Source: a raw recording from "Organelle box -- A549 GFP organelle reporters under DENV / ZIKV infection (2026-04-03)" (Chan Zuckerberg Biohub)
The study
Live A549 human lung adenocarcinoma cells, each well carrying one GFP-tagged organelle marker, were imaged in 3D every 6 h on a spinning-disk confocal, in two uninfected replicate wells, a dengue-virus well and a Zika-virus well.

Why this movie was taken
It is one of 8 fields from the dengue well (C4) with this marker, part of a systematic collection and not chosen for what it shows; fields of one well may overlap. Left: GFP-tagged RPL36, a marker for ribosomes, as the archive's maximum projection, which may not span the cells' whole depth; reduced in size, gamma 0.7, fixed contrast, brightest parts can saturate. Right: label-free phase reconstructed from brightfield, one plane. Scale 0.352 µm per pixel. Only 4 frames, at 0, 6, 12 and 18 h after the first frame; filming began a few hours after virus was added (exact delay and dose not given). No channel reports which cells are infected. Cells can move, divide or detach unseen between frames. No correction for bleaching, drift or focus was added.

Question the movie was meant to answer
Do the distribution or brightness of the ribosome marker, or the shape and number of the cells, change over 18 h in a dengue-exposed well, and if so how?

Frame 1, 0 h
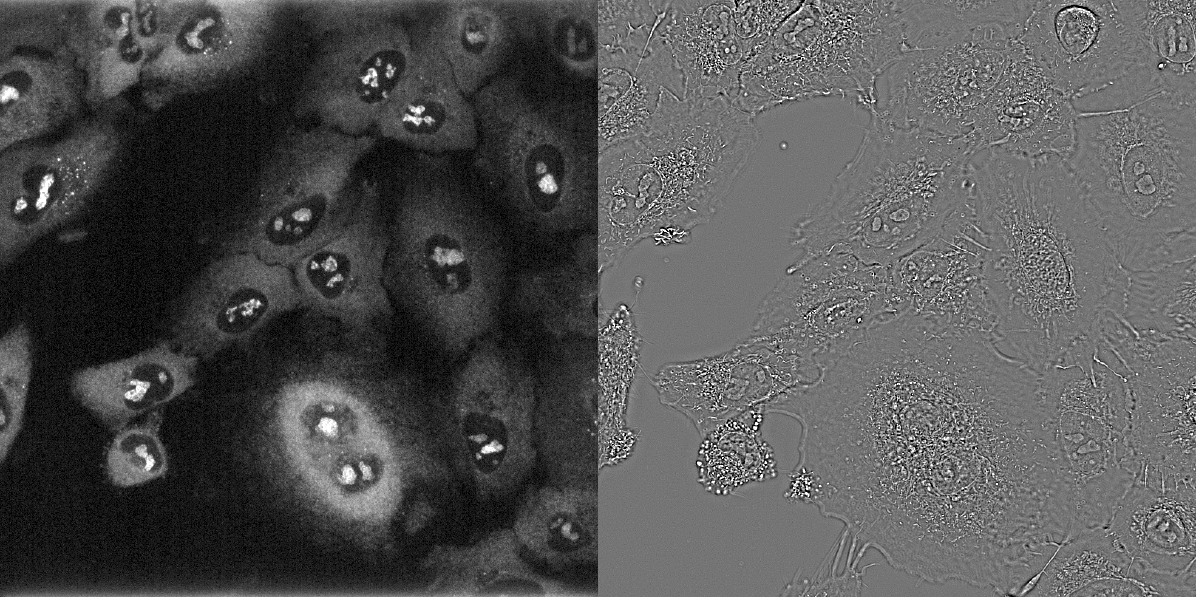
These A549 lung epithelial cells are making ribosomes, and tagged RPL36 marks two stages of that pathway. RPL36, a protein of the large (60S) subunit, is made in the cytoplasm, imported into the nucleus and assembled onto ribosomal RNA in nucleoli; the subunits then leave through nuclear pores to translate mRNA. The signal fits this: nucleoli are brightest, nucleoplasm is dark and cytoplasm is diffusely filled. The marker cannot separate mature ribosomes from unassembled protein.

Dengue's positive-strand RNA genome is translated by host ribosomes at the ER and, in other work, infection remodels ER membranes and represses host translation. The experiment asks whether that pressure alters nucleoli, the cytoplasmic pool or cell survival. No channel shows which cells are infected.

At this early time most cells are flat, spread and joined in a partial sheet beside bare substrate, with compact or lobed nucleoli and no general sign of damage. Cells already differ: one very large cell has two nuclei and strong perinuclear RPL36, probably because it is thicker there, and perhaps after failed cytokinesis. A small, contracted, granular cell at the sheet's edge may be stressed, yet keeps bright nucleoli. A few cells carry cytoplasmic puncta, possibly lysosomes or protein aggregates. This variety is the baseline, not evidence of infection.

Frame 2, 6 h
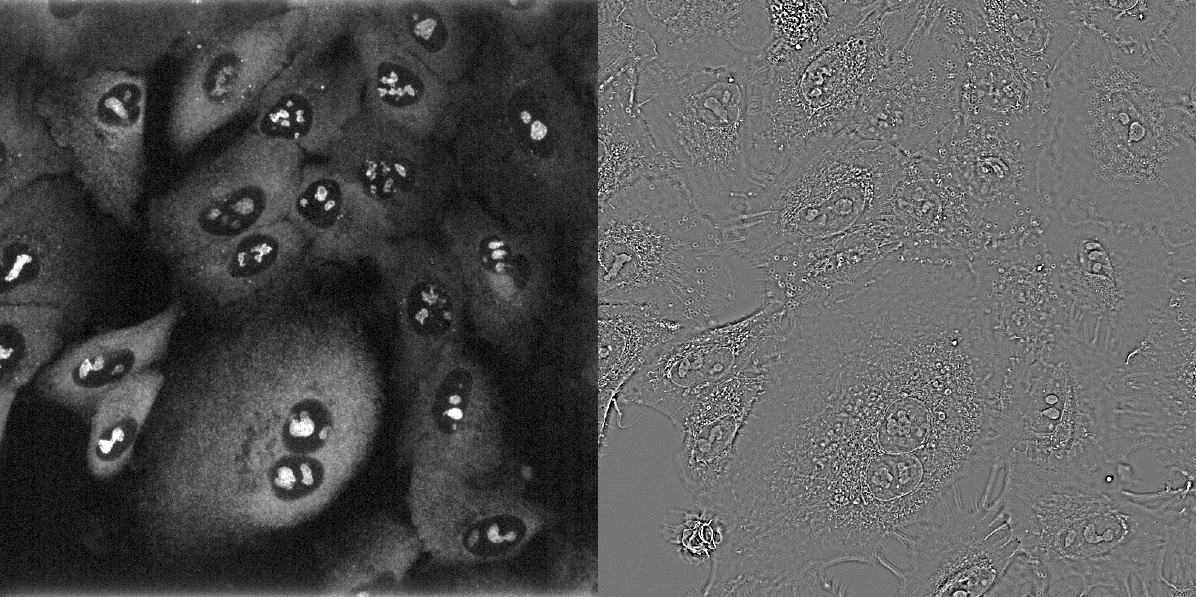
The cells are spreading and migrating, and the sheet has closed most of the bare gap. The small granular cell at its edge has flattened into a tapered shape beside its neighbour, keeping a similar lobed nucleolus. My earlier suggestion that it was stressed now looks weak; it was probably only temporarily contracted.

The giant binucleate cell changed most. Its RPL36, formerly a tight perinuclear ring, now extends through a broad cytoplasm, and its nuclei lie closer together with darker nucleoplasm. The cell has probably flattened, leaving less ribosome-filled cytoplasm above and below the nuclei, although a focus shift could add to this. Small RPL36-poor spots beside the nuclei are probably vesicles or other organelles that exclude ribosomes; phase shows round granules in that region. They are not specific evidence of dengue replication.

Nucleoli remain bright and well defined in nearly all cells, so there is no visible collapse of ribosome assembly sites. Translation itself is not measured.

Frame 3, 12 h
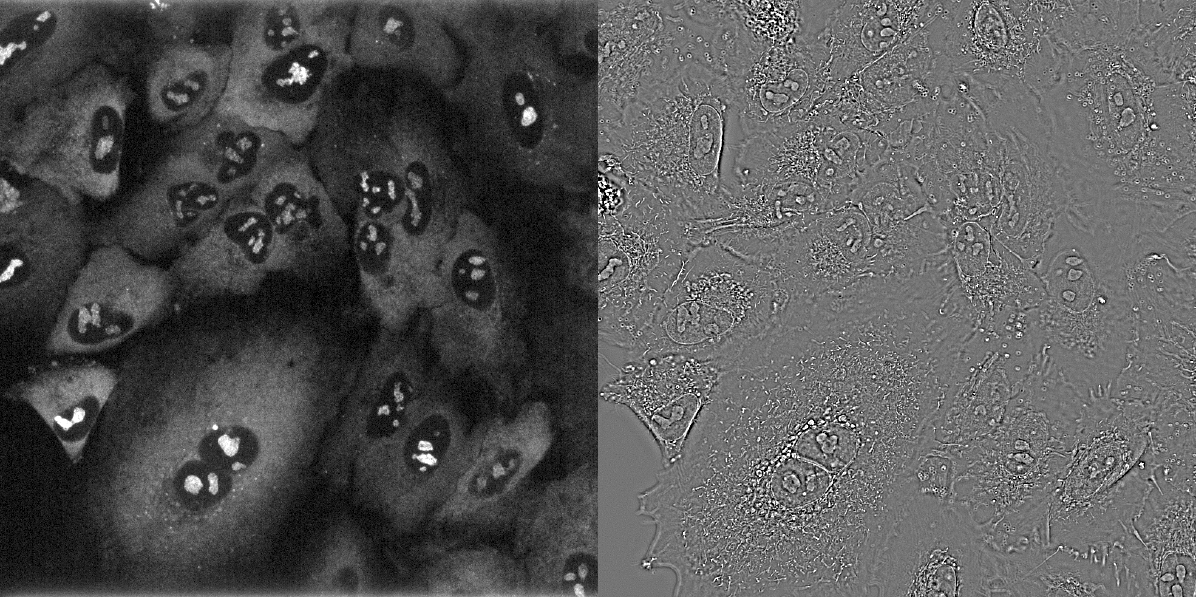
The cells are still migrating and reshaping, and their ribosome assembly sites persist. The two small neighbours beside the giant cell have separated: one has broadened, while the other has drawn into a triangle with inwardly curved sides, as expected when actomyosin tension pulls between adhesions at the corners. The triangular cell's nucleoli stay very bright while the broad cell's have dimmed by about a third, so nucleolar RPL36 differs even between adjacent cells.

The giant cell has moved and spread further, and its two nuclei now press together. Its cytoplasmic RPL36 is somewhat fainter, probably because nearly the same pool fills a thinner, wider cell; bleaching or reduced synthesis could contribute. The RPL36-poor patch has faded and small bright puncta now lie near the nuclei, where phase shows crowded granules. These may be lysosomes or aggregates; their identity is unknown.

In the upper sheet, at least two cells have rounded RPL36-free pockets a few micrometres wide pressed against or indenting the nucleus. Some may be vacuoles, others nuclear lobes without nucleoli; phase gives them no clear wall in its one plane. More nuclei also crowd this region, through division, migration or both. Nothing here separates infected from uninfected cells, and widespread cell loss is not evident.

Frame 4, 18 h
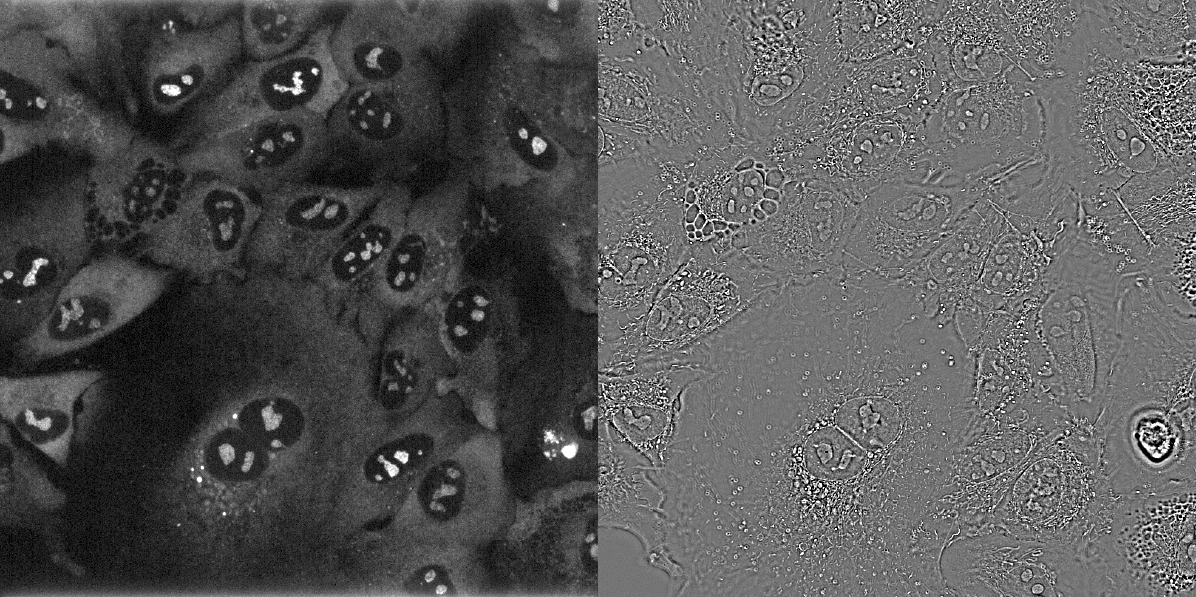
The cells now diverge more strongly, with stress or death in a few while most keep well-formed nucleoli. One cell in the upper sheet has RPL36-free vacuoles, mostly 2 to 4.5 µm wide, packed around an intact nucleus, and phase shows them as a foam of clear compartments. Swollen endolysosomes, macropinosomes or dilated ER could produce this. Its history is unresolved, but cells in this part of the sheet already had RPL36-free pockets beside their nuclei at 12 h, so it may have vacuolated in place. Foamy cells also appear at the opposite edge of the field, and one keeps bright nucleoli amid smaller RPL36-poor compartments. Zika virus induces such vacuoles in neural progenitors [PMC9555206], but the form alone is not diagnostic.

Another cell has rounded and shrunk, with RPL36 in bright clumps. It is probably dying, since mitosis should disperse nucleolar protein.

The giant cell's cytoplasmic RPL36 falls sharply, and its nucleoli, until now nearly steady, dim by about 40% but keep their shape. Its summed RPL36 signal drops by roughly a third as it spreads, so spreading alone does not explain the loss; reduced synthesis, ribosome loss, bleaching or focus could. The triangular neighbour's nucleoli dim too, whereas a large cell in the upper sheet keeps its brightness. The giant cell's puncta are brighter and gathered beside one nucleus among granules, which suggests aggregates or ribosomal protein being cleared by autophagy. No infection label assigns any one cell's change to dengue.

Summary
RPL36 enters the nucleus, joins ribosomal RNA in nucleoli and leaves in 60S subunits that translate in the cytoplasm, so the marker shows both assembly sites and the cytoplasmic pool. From 0 to 6 h the cells migrated and spread, cutting bare substrate from about 14% to 4% of the field, and a contracted edge cell recovered a flattened shape. By 12 h the two small neighbours had separated, more nuclei crowded the upper sheet, and a few had RPL36-free pockets against them. At 18 h one cell was packed with vacuoles, foamy cells lay at the opposite edge, and another had rounded with clumped RPL36, probably dying. Most nucleoli stayed distinct throughout.

The giant binucleate cell changed in two phases. To 12 h its RPL36 mainly spread outward: perinuclear brightness fell by roughly 40%, yet its rough summed signal did not decline below the starting value, as redistribution and thinning predict. From 12 to 18 h that sum fell by about a third and its nucleoli dimmed by about 40%. Ribosome loss or reduced synthesis could cause this, as could focus. A large cell in the upper sheet kept its nucleolar brightness, which argues against uniform bleaching as the sole cause.

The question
Yes for the cells' shape, less clearly for the ribosome marker. Nucleolar localization persists in nearly all cells across all four frames. Cytoplasmic RPL36 falls clearly in the giant cell and slightly in its two small neighbours at 18 h, but rises in some others, and the field as a whole does not dim. Nuclei in view go from about 23 (0 and 6 h) to about 26, so there is no widespread loss. Gap closure is not a dengue effect, since uninfected fields close theirs too. Vacuolation and rounding differ: the area of strongly granular, foamy or refractile cell material in phase is 8 to 10% at 18 h in this and two other dengue fields, against 1.5 to 3% in three fields from the two uninfected wells, having begun in overlapping ranges. Foamy vacuolated cells appear in all three dengue fields and none of the uninfected ones. This supports a late dengue effect, but there is one dengue well, its fields may overlap, and no label shows which cells are infected.

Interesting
1. The giant cell's nuclei are about 5 µm apart at 0 h, nearly touch at 6 h and share a flattened boundary at 12 and 18 h. Their centres approach only from about 22 to 17–18 µm, while each nucleus widens from roughly 17 to 21 µm, so widening helps close the gap. Flattening of the cell would do this, with or without microtubule motors. Binucleate cells in uninfected fields also have abutting nuclei, so dengue need not be involved. Faster imaging with labelled microtubules and nuclear envelopes, plus dynein inhibition, would test this; a membrane dye should confirm that it is one cell.

2. That cell's RPL36 puncta gather beside the nuclei as its diffuse pool fades. This could be autophagic clearance of ribosomes or aggregation of tagged protein. Confidence is moderate for the association and low for mechanism. LAMP1 or LC3 co-labelling, a pH-sensitive RPL36 tag and autophagy inhibition would help, as would a second 60S marker.

3. Vacuolation is not limited to one cell, and its foamy form separates the dengue fields from the uninfected ones examined. Small RPL36-free pockets beside nuclei are not enough, since uninfected cells have them too. The foam could be endolysosomal swelling, macropinocytosis or ER dilation; Zika virus induces vacuoles in neural progenitors that are considered a sign of paraptosis [PMC9555206]. Confidence in a viral link is moderate, and low for mechanism. Dextran uptake, LAMP1 and ER markers, and dengue NS3 or dsRNA staining in replicate wells would discriminate.

